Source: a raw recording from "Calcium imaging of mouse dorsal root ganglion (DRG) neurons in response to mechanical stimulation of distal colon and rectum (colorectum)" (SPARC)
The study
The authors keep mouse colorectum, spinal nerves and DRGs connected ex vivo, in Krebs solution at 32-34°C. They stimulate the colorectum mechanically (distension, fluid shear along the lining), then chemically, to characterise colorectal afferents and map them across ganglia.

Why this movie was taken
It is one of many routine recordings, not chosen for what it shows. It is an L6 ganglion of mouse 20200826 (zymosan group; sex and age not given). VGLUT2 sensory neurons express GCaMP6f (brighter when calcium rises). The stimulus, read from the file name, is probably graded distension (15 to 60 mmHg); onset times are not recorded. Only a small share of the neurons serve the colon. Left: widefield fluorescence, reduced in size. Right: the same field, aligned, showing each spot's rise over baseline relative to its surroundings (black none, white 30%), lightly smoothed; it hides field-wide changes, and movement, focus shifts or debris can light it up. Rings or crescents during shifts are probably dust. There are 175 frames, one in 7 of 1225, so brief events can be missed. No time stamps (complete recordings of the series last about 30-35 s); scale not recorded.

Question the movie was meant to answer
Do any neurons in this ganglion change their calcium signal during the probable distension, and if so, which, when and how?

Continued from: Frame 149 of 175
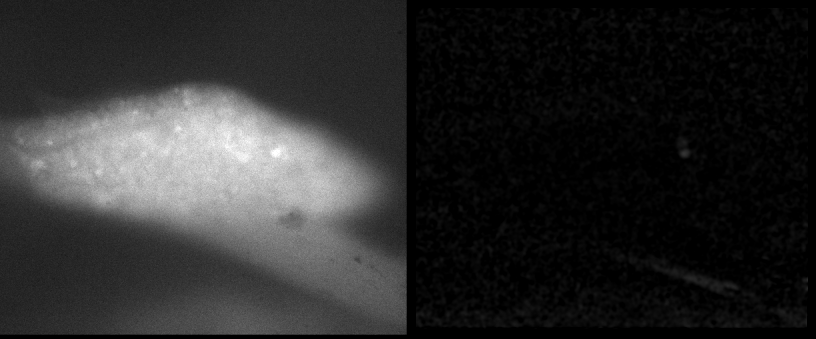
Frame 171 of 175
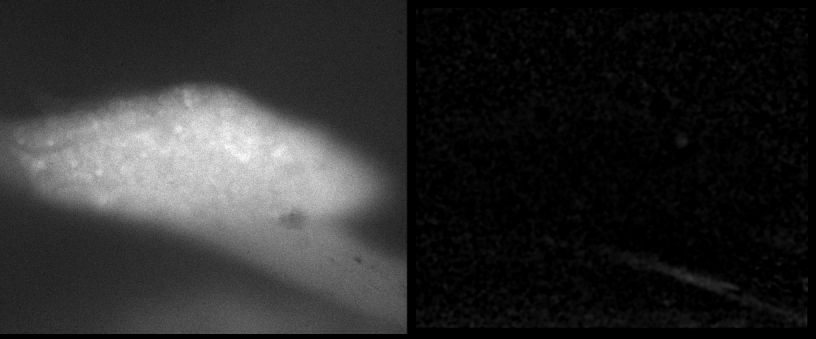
The blunt-end bright soma probably sustains a modest calcium rise, then clears it, while the marginal neurons finish fading and stay silent. Its signal holds near 4-5% for about 2 s at the usual recording length, then fades to baseline over a little more than a second, with one brief rebound, as GCaMP6f would after firing slows or stops. The nerve-edge streak changes only gradually through this hold and decline, so slow calcium clearance fits better than displacement. This makes the rise more credible as firing, though its onset overlapped a slow drift.

In the final frames the soma also dims and blurs in the raw view, after its rise has already gone, so focus loss probably adds to the dimming. The dim patch on its marginal side persists throughout at 2-3%, weakening and recovering without following the bright soma, so the two are probably separate cells. A slow focus drift could also hold such a faint patch up.

No further slide occurs, and the ganglion stays near rest. Because the bright soma is active while the marginal group is silent, it is unlikely to share their drive. Spontaneous firing or a different target could explain it.

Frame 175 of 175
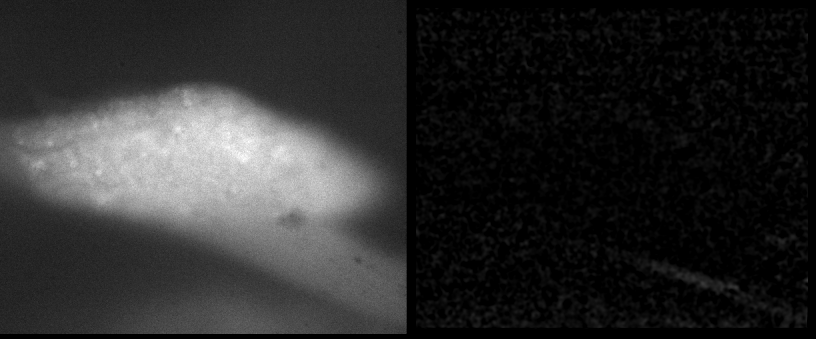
The ganglion ends almost quiet, with no neuron convincingly starting to fire. The dim patch beside the blunt-end bright soma keeps a faint rise that eases slightly, and the map turns grainier in the last frame, so its final weakening is not evidence of calcium clearance. The marginal neurons stay at baseline, and the nerve-edge streak persists, as expected with the tissue at rest.

Over the whole recording, the ganglion slid out and back four times, each slide starting 33 sampled frames after the last and lasting about 25, the fourth by far the largest. The third and fourth neurons and the fourth's newer neighbour give the best evidence of calcium activity. They rose within about 1 s of a slide, and the sustained signals fell within 1-2 s of the return. The third did so from the first slide, the other two strongly in the second and fourth. The tip cell also followed the second to fourth. Afferents responding to pressure steps would behave this way, whereas spontaneous bursts would rarely keep such timing. The weak third response is unexplained, and the blunt-end cells are probably not step-driven. With no pressure record, colonic origin remains likely rather than shown.

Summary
Sensory neurons of the L6 ganglion send one axon branch to the periphery and one to the spinal cord. Spikes reaching the soma open calcium channels and brighten GCaMP6f, which fades as pumps clear the calcium. Times below assume the usual 30-35 s recording.

The ganglion slid out of place and back four times, at frames 7-32, 40-64, 73-97 and 106-130. Each slide lasted about 4-5 s, with rests near 1.5 s, and the fourth was about three times larger than the others. Published work with this kind of preparation distended the colorectum in four 5-s steps of 15, 30, 45 and 60 mmHg (PMC6513768), so the filling gut was probably tugging the nerve. The third neuron rose to 10% in the first slide. In the second, the third and fourth neurons, the fourth's newer neighbour, a tip cell and a diffuse patch rose together; the fourth faded during the hold, while its neighbour held until the return. The third slide drew little except from the tip cell. In the fourth, the three marginal neurons rose most strongly overall (the fourth to 24%), held, and cleared over 1-4 s. The blunt-end cells were active before, between and after slides.

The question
Probably yes. At least three marginal neurons, and probably the tip cell, changed their calcium in step with the slides. The three reached half their rise about 0.5-1 s after a slide began, plateaued or adapted while the tissue was still, and fell after it returned. If the slides are the pressure steps, the third neuron responded from the first, and the fourth and its neighbour clearly from the second.

Focus and position are poor explanations. Other compact somata kept nearly constant contrast, and lost a little in the fourth slide while these cells brightened. The cells were bright and dark at similar tissue positions (frames 60 and 80), and their decays outlasted the return. Another recording of this ganglion shows slides at matching times, with the newer neighbour again active in the second and fourth. One recording from another mouse has two slides of the same length and spacing, while a shear-flow recording moves irregularly. A distension recording from a T12 ganglion showed no slides, so their absence would not exclude distension. Still missing are a pressure trace and proof that these cells serve the colon.

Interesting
1. The ganglion's own movement may serve as a stimulus clock. Slides starting every 33 frames match a programmed protocol, and the main responses follow them. Confidence is high that the timing is regular, moderate that it marks distension. A synchronised pressure trace would settle it; moving the nerve without filling the gut, and blocking spikes with lidocaine, would show whether traction itself excites the axons.

2. Neighbouring neurons adapted differently. The fourth faded within 2-3 s of its peak in the second slide but held in the fourth, while its neighbour held in both. Adaptation may depend on stretch intensity as well as cell type. Confidence is moderate in the pattern, low on cause. Repeated identical steps and longer holds would test it.

3. Responses did not grow steadily: the third slide, displaced about as far as the second, evoked little. In the other recording of this ganglion the third slide came late and was small, with weak responses too. Incomplete filling, a change in gut tone or adaptation after the second step could explain this. Confidence is moderate that it is real, low on why. Randomised step order with pressure and gut-diameter recording would separate these.

